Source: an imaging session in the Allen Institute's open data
# The first hour with eight new pictures in the upper layers of mouse visual cortex

A picture is new only once, and this patch of visual cortex seems to register the occasion. When a trained mouse met eight photographs it had never seen, the local response was usually strongest at first sight. By the picture's next appearance, typically a minute or a few later, the response had lost a quarter to a third of its size on average. One picture happened to arrive late, after the others had settled, and it still drew a full first-sight response.

The hour held other surprises. The cells distinguished one picture well, yet the mouse almost never reported it. Small eye movements handed a picture from one cell to another. Two probable dendrites signalled the arrival of a picture in all-or-none fashion. And the most dramatic change of all, an apparent replacement of the active cells, was probably in part optical.

## The circuit and the experiment

Excitatory neurons in layer 2/3 of primary visual cortex combine input from layer 4 with local inhibition and feedback, and send the result to higher visual areas. Here they carried the calcium indicator GCaMP6f and were imaged 31 times a second, 175 micrometres deep, in one five-month-old male mouse.

The field held 91 active profiles, called cells below, although many are probably dendrites or have no clear outline. Between them lies the neuropil, the mesh of axons and dendrites whose glow pools the activity of many excitatory neurons. All responses are percentage changes in fluorescence. Cell responses exclude the neuropil's contribution.

A picture flashed for a quarter of a second every three quarters of a second. After a run of repeats, here called a visit, it changed to another, and a lick before the next flash earned water. Each picture had about 30 visits, and 4% of flashes were omitted. The mouse had learned the task with other pictures. It ran almost constantly, at a median of 26 cm/s, and reported 55% of changes in time during the first 40 minutes and 19% afterwards. On 49 of its 141 misses it licked just too late. Pictures are numbered here from most to least often reported.

## Novelty seems to wear off one picture at a time

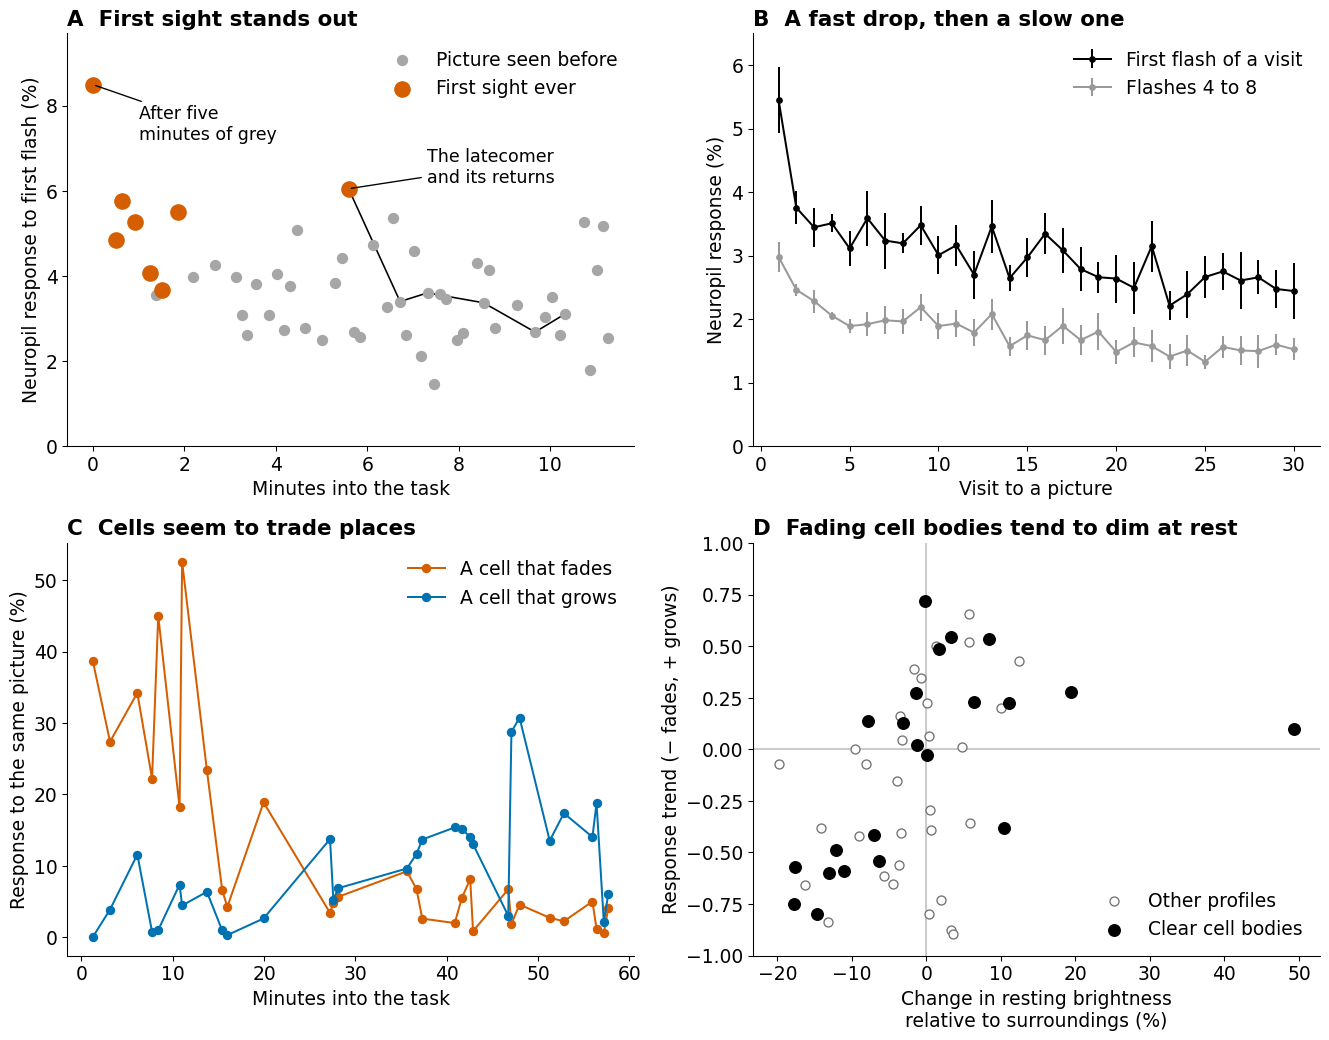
The neuropil brightened by 5.5% on average at the first flash a picture ever made, or 5.0% without the very first flash, which followed five minutes of grey. The first flash of the second visit gave 3.8%, and the last ten or so visits gave 2.5% (panels A and B). Seven pictures dropped between their first and second visits, and the eighth barely changed. For six, first sight gave the largest opening response of the hour. The cells followed a similar but noisier course, averaging 1.9% at first sight, 1.1% on the next two visits and 0.9% late in the session. Bleaching is no explanation, since the neuropil's resting brightness varied by only about 3% during the task.

The start of the task was unusual in other ways. Seven first sights fell within two minutes, when the pupil was wide, the eye was mostly turned aside and the first five changes brought free water. The case for novelty therefore rests largely on the latecomer. Picture 2 did not appear until 5.6 minutes in, when the pupil had narrowed, the eye had settled and changes to the other pictures were drawing 3.4%. It drew 6.1%. On its return a minute later it drew 3.4% too.

Absence restored part of the response. For a given picture and time in the session, a return within half a minute drew 2.4%, and a return after more than four minutes drew 3.4%, still well short of first sight.

The circuit thus appears to hold a picture-specific trace that forms within one visit and survives the other pictures shown in between. Other work with this task shows that new pictures drive excitatory cells more than long-familiar ones do. They also drive VIP interneurons, which can release excitatory cells from inhibition (Garrett and colleagues, 2020). This session suggests that a large step towards familiarity is taken at the first encounter. Lasting depression of the synapses that a picture uses would produce it, as would a rapid loss of disinhibition. Neither was measured.

## The active cells seem to be replaced, but the focus probably moved too

Of 56 cells selective for a picture, 21 faded significantly over the hour and 9 grew (panel C above). In the last 20 minutes the typical fading cell kept only a fifth of its early response. Just two of the ten strongest early responders were among the ten strongest late ones. The pattern of responses across cells and pictures correlated at about 0.9 within the first or last 20 minutes, but at only 0.41 between them. Virtually all these trends kept their direction at matched gaze and running speed.

This looks like rapid rewriting of the code. However, the cells that faded also tended to grow dimmer against their surroundings at rest, on the grey screens before and after the task (panel D). Among the 22 selective cells with clear cell bodies, the change in resting brightness predicted the response trend with a correlation of about 0.7. The link was weak in the other profiles. The tissue also slid about 20 micrometres sideways. Most probably it moved in depth as well, carrying some cells out of focus and others in.

Some of the change is likely real. The neuropil, which should be little affected by a small shift of focus, also weakened, and unevenly. Between the first and last thirds of the task, first sights aside, it lost two thirds of its response to picture 2 and almost none for pictures 6 and 7. Three profiles that preferred picture 2 lost over 80% of their response without dimming against their surroundings. But the pupil widened by 28% over the same period, and changing arousal is known to contribute to such drift (Sadeh and Clopath, 2022). The turnover cannot be credited to learning.

## Each picture recruits a few scattered cells, in two waves

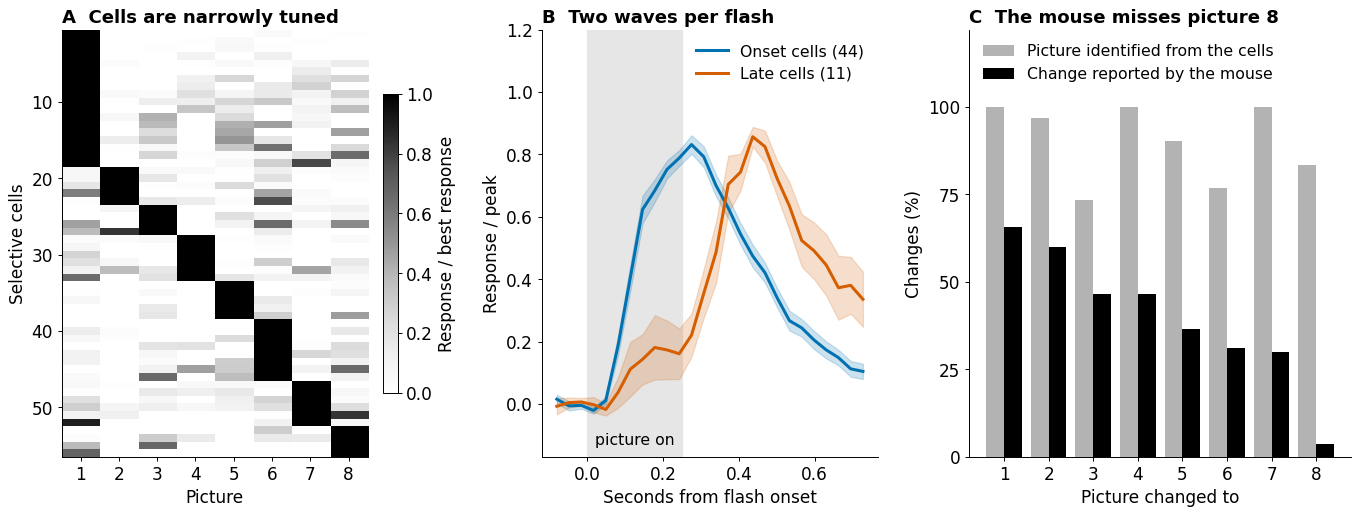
The circuit was quiet without pictures: 71 of the 91 cells produced no large calcium transient in five minutes of grey screen. With pictures it was highly selective (panel A). Of the 56 selective cells, 41 answered only one picture with more than half their best response, and 50 had the same favourite on alternate visits. Picture 1 claimed 18 cells, and the others four to eight each. A single flash was enough to identify the picture 84% of the time in held-out visits, against a chance level of 12.5%.

Most selective cells responded to a picture's arrival. These 44 reached half their peak at a median of 128 ms. Another 11 did so at about 350 ms, a tenth of a second after the picture had gone (panel B). The strong late responders stayed silent when a flash was omitted, so they need the picture and do not simply keep its rhythm. One cell answered the arrival of picture 2 and the departure of picture 1. The likely reason is that a return to grey is itself a stimulus, reversing the local contrast that the picture introduced.

Neighbours were no more alike in their preferences than distant cells. Cells within 60 micrometres shared a favourite 16% of the time, and so did cells farther apart. Flash-to-flash fluctuations were nearly independent, with a mean correlation of 0.01. This fits the intermingled arrangement of preferences familiar from rodent visual cortex.

## The cortex distinguishes a picture that the mouse does not report

The mouse reported only 1 of 28 changes to picture 8, compared with 30% to 66% for the other pictures (panel C above). Counting late licks raises this only to 3 of 28, against 43% to 83%. The mouse usually braked before licking, but it braked for only two of those 28. It missed the picture just as consistently early on, while it was still working well. Yet the cells identified picture 8 on 25 of its 30 arrivals.

In these cells, picture 8 lacked strength. It gave the smallest average response at a change, 0.4% against 0.6% to 1.6% for the others. That was no more than the worn-down response to the flash before it. A downstream circuit that watches for a jump in total activity would overlook it, however distinct its pattern. A model built on depressing synapses reproduces some of the unevenness with which mice detect different pictures in this task (Hu and colleagues, 2021).

That account remains a guess here. Picture 3 was nearly as weak and was reported 47% of the time, and the neuropil did jump for picture 8. Across the eight pictures, response size did not significantly predict detection. Nor did these cells predict single decisions. For a given picture and time in the session, they responded about equally on hits and misses, even with late licks set aside. They identified the picture on 93% of hits and 90% of misses. Whatever decided the lick left no clear mark on the first response of this patch.

## An eye movement hands the picture to other cells

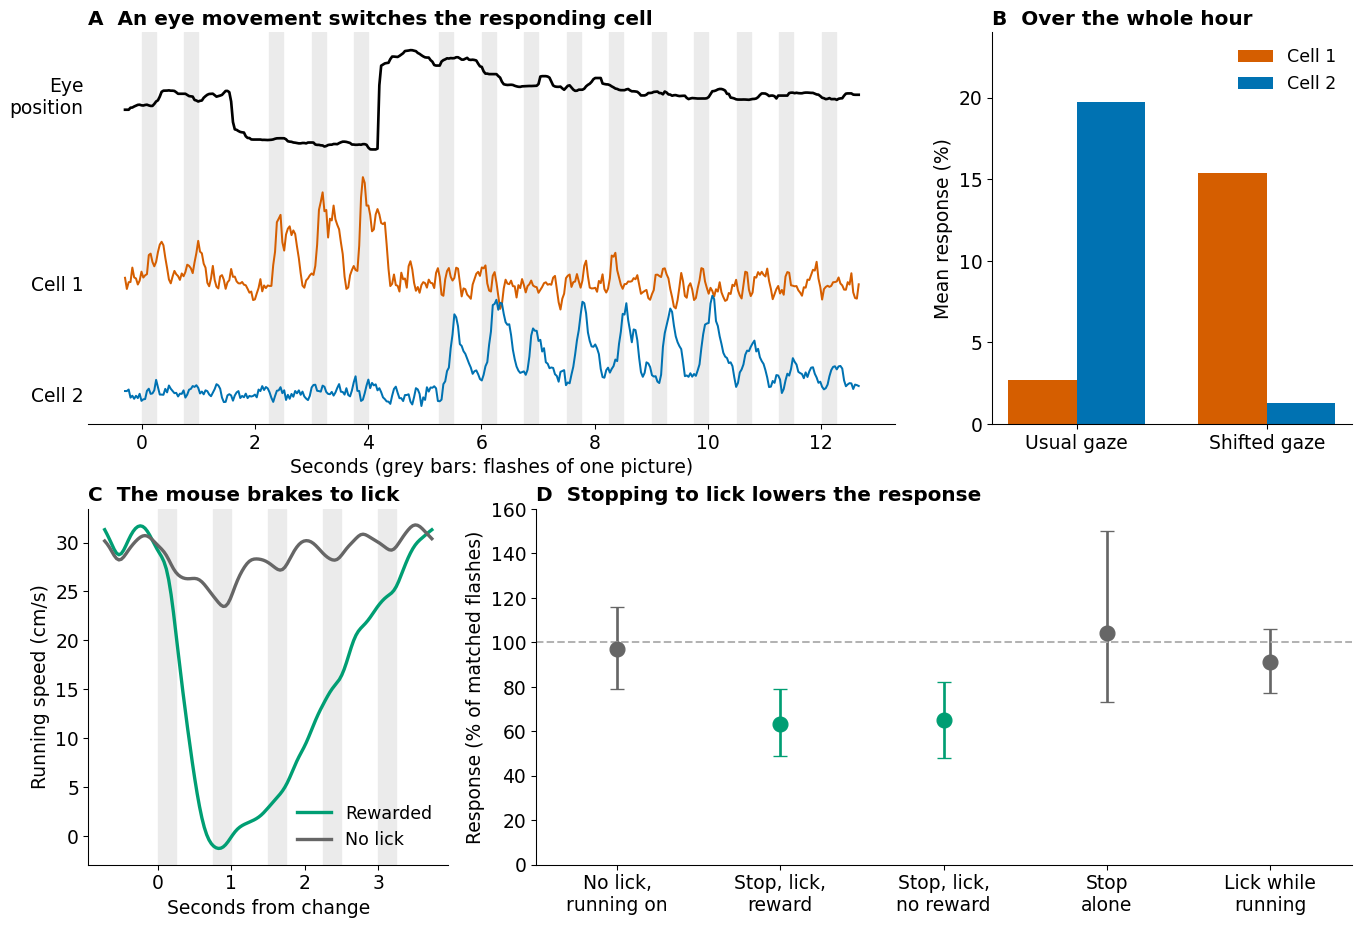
The mouse's eye rested mostly in one position, but for about a tenth of the flashes it had shifted sideways, by something like five degrees. For some cells this mattered about as much as changing the picture. In panel A one picture repeats throughout, with two omitted flashes. When the eye jumps, one cell begins responding strongly. When it jumps back, that cell stops and another takes over.

Over the hour, the shift raised the first cell's response from 3% to 15% and cut the second's from 20% to 1% (panel B). Both effects held in each half of the session. In all, 12 of the 56 selective cells followed eye position within single visits, allowing for running, licking and pupil size. Chance would give fewer than one. Seven preferred one direction and five the other, which a general rise in arousal would not readily produce.

The probable mechanism is simple. Each cell views a small region of the retinal image, and an eye movement slides a different fragment of the photograph into it. On this view, a cell that seems to recognise a picture is responding to a local feature, and some of its apparent unreliability is faithful reporting of where the eye points.

## Repetition weakens responses, and stopping to lick weakens them further

Within a visit, the selective cells' summed response fell to 57% of its opening size by the fifth to ninth flashes. The figure was 56% on visits when the mouse did not lick at the change, so this adaptation needs no reward. Twenty cells weakened significantly and three strengthened. Each cell's tendency was consistent across alternate visits, with a correlation of 0.75. Adaptation was uneven. Clear cell bodies together kept 85% of their response, and the typical one hardly adapted, while the other profiles kept 41%. Short-term synaptic depression is the usual explanation for such adaptation.

The mouse's own action added a brief dip. On rewarded changes it went from about 30 cm/s to a standstill in under a second (panel C above). The next flash drew only 63% of the response expected for that picture, place in the visit and time in the session (panel D, with 95% intervals). Two flashes later the response was back to 90%.

Water was not required, because stopping for an unrewarded lick gave 65%. Licking while running had little effect, and steady speeds from about 15 to 55 cm/s made almost no difference. Stopping without licking showed no dip, but it was too rare to settle the point.

Running is known to raise visual responses in these neurons (Pakan and colleagues, 2016), and an abrupt halt may briefly withdraw that boost. But the tissue also shifted by two to three micrometres at these stops, and blood flow can alter fluorescence too (Yogesh and colleagues, 2025). Cells that preferred other pictures dipped at the same moment by about a fifth as much, so a shared dimming probably explains only part of the effect.

## Two probable dendrites announce a change in all-or-none fashion

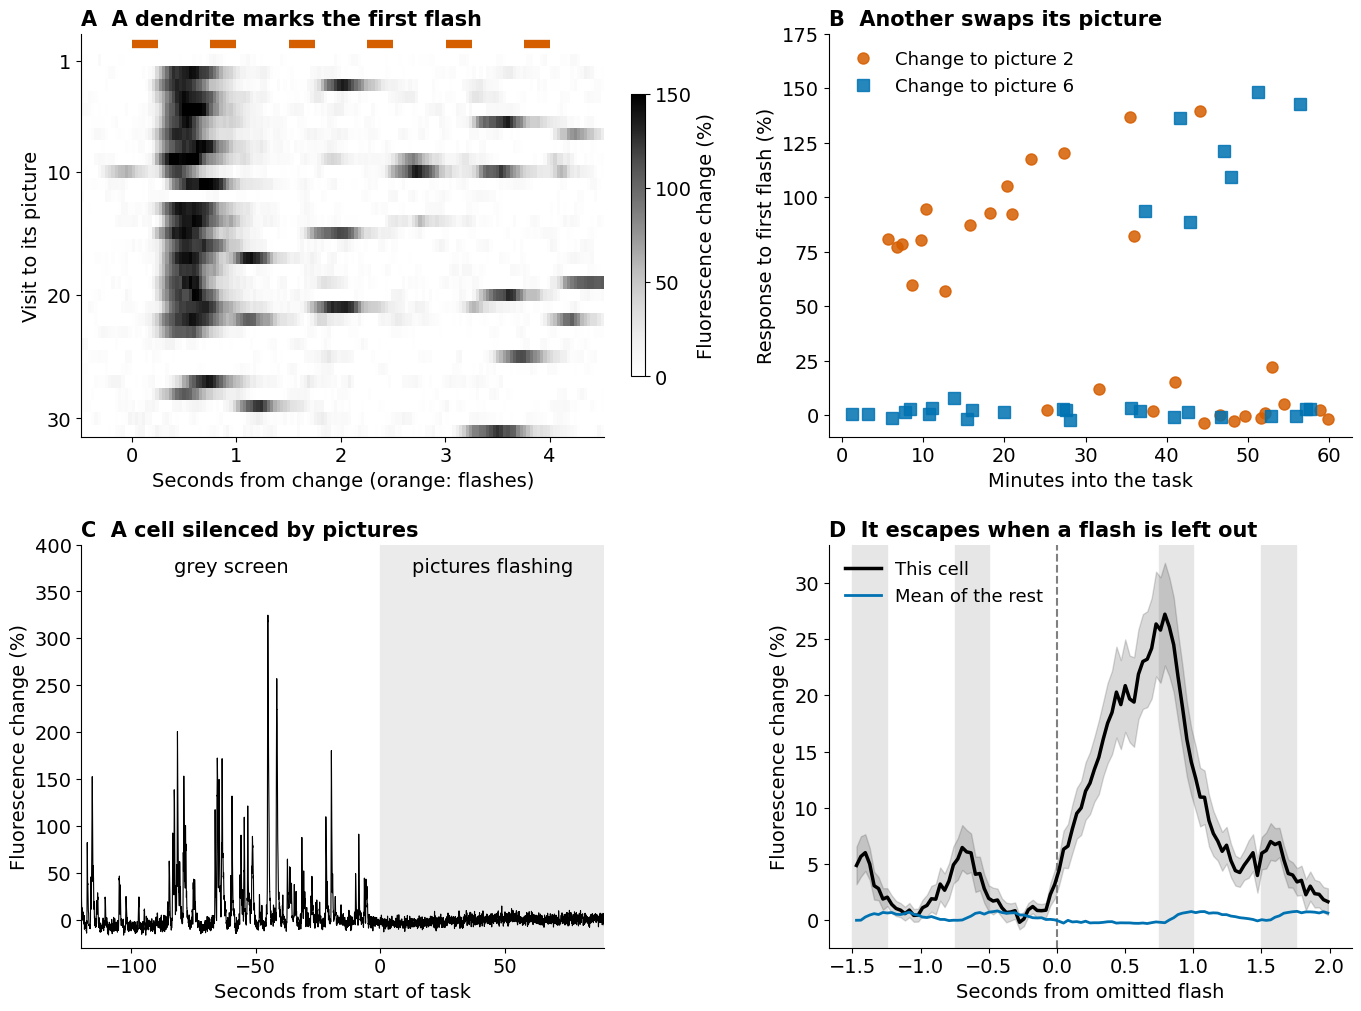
Two of the sharpest change signals came from profiles too thin to be cell bodies. One, a short streak, produced a large event on 23 of the 31 arrivals of picture 5 (panel A). It did so on 2 of 210 changes to other pictures and on only 7% of that picture's repeats, although repeats were so common that they supplied most of its events. At arrivals there was almost no middle ground: successes averaged 116% and failures 1%. The response lasted about half a second, compared with roughly 0.3 seconds in strongly responding cell bodies.

This profile did not need a lick. It fired on 19 of 21 arrivals followed by a prompt or late lick, and on 4 of 9 with none. That gap may reflect the hour, since six of its eight failures came in the last eleven minutes, when the mouse seldom responded. The other two, including the picture's first sight, came while the eye was turned aside.

The second profile, a small bright spot, behaved similarly but changed its preference (panel B). In the first half hour it answered 13 of 14 changes to picture 2 and none of 14 changes to picture 6. In the second half hour it answered 3 of 16 and 7 of 16. Loss of focus cannot easily explain this, because its events for picture 2 grew larger as they became rarer. Picture 6 had occasionally triggered it on repeats from early on, so an existing input seems to have gained influence. A change of behavioural state, or a second dendrite entering the same spot, cannot be excluded.

These may be the ascending dendrites of deeper neurons. In layer 5 cells of mouse visual cortex, spike bursts above about 90 per second trigger a dendritic calcium spike (Shai and colleagues, 2015). Such a threshold would turn graded adaptation into a yes-or-no message, which the fresh first flash usually triggers and the weakened repeats usually do not. This is a hypothesis: the parent cells were not seen, and a saturated indicator would also make large events look alike.

## One cell is released when the pictures pause

Only one of the 91 cells responded significantly to omitted flashes. It was also by far the most active cell on the opening grey screen, with 18 calcium events a minute. When the pictures began it produced none for a full minute (panel C above).

Through the task, each flash held it below one event a minute for roughly 0.4 seconds. It then recovered, reaching 15 a minute around the time the next flash arrived. When that flash was omitted, its rate rose to 29 a minute and its fluorescence kept climbing (panel D). It fired on 25% of omissions, compared with 6% of ordinary flash cycles, and mostly when the mouse was running fast.

This resembles a signal of violated expectation, but the cell's activity on a plain grey screen suggests something simpler. It probably receives steady excitation, is inhibited by the pictures, and escapes whenever the inhibition lapses. During fast running its rate in omissions did exceed its grey-screen rate, so rebound or expectation may add something. Similar ramps are known in VIP interneurons with familiar pictures and are rare in excitatory cells (Garrett and colleagues, 2020). This cell is classed as excitatory by its genetic label alone.

## What this patch of cortex reports

In this one mouse, the identity of the active cells said which picture was present and, for some cells, where the eye was pointing. The size of the response reflected how recently and probably how often that picture had been seen, more clearly in the neuropil than in the cell bodies. There was one decline over seconds and another, apparently begun at first sight, that lasted for minutes or more. The cells identified the picture whether or not the mouse acted on it.

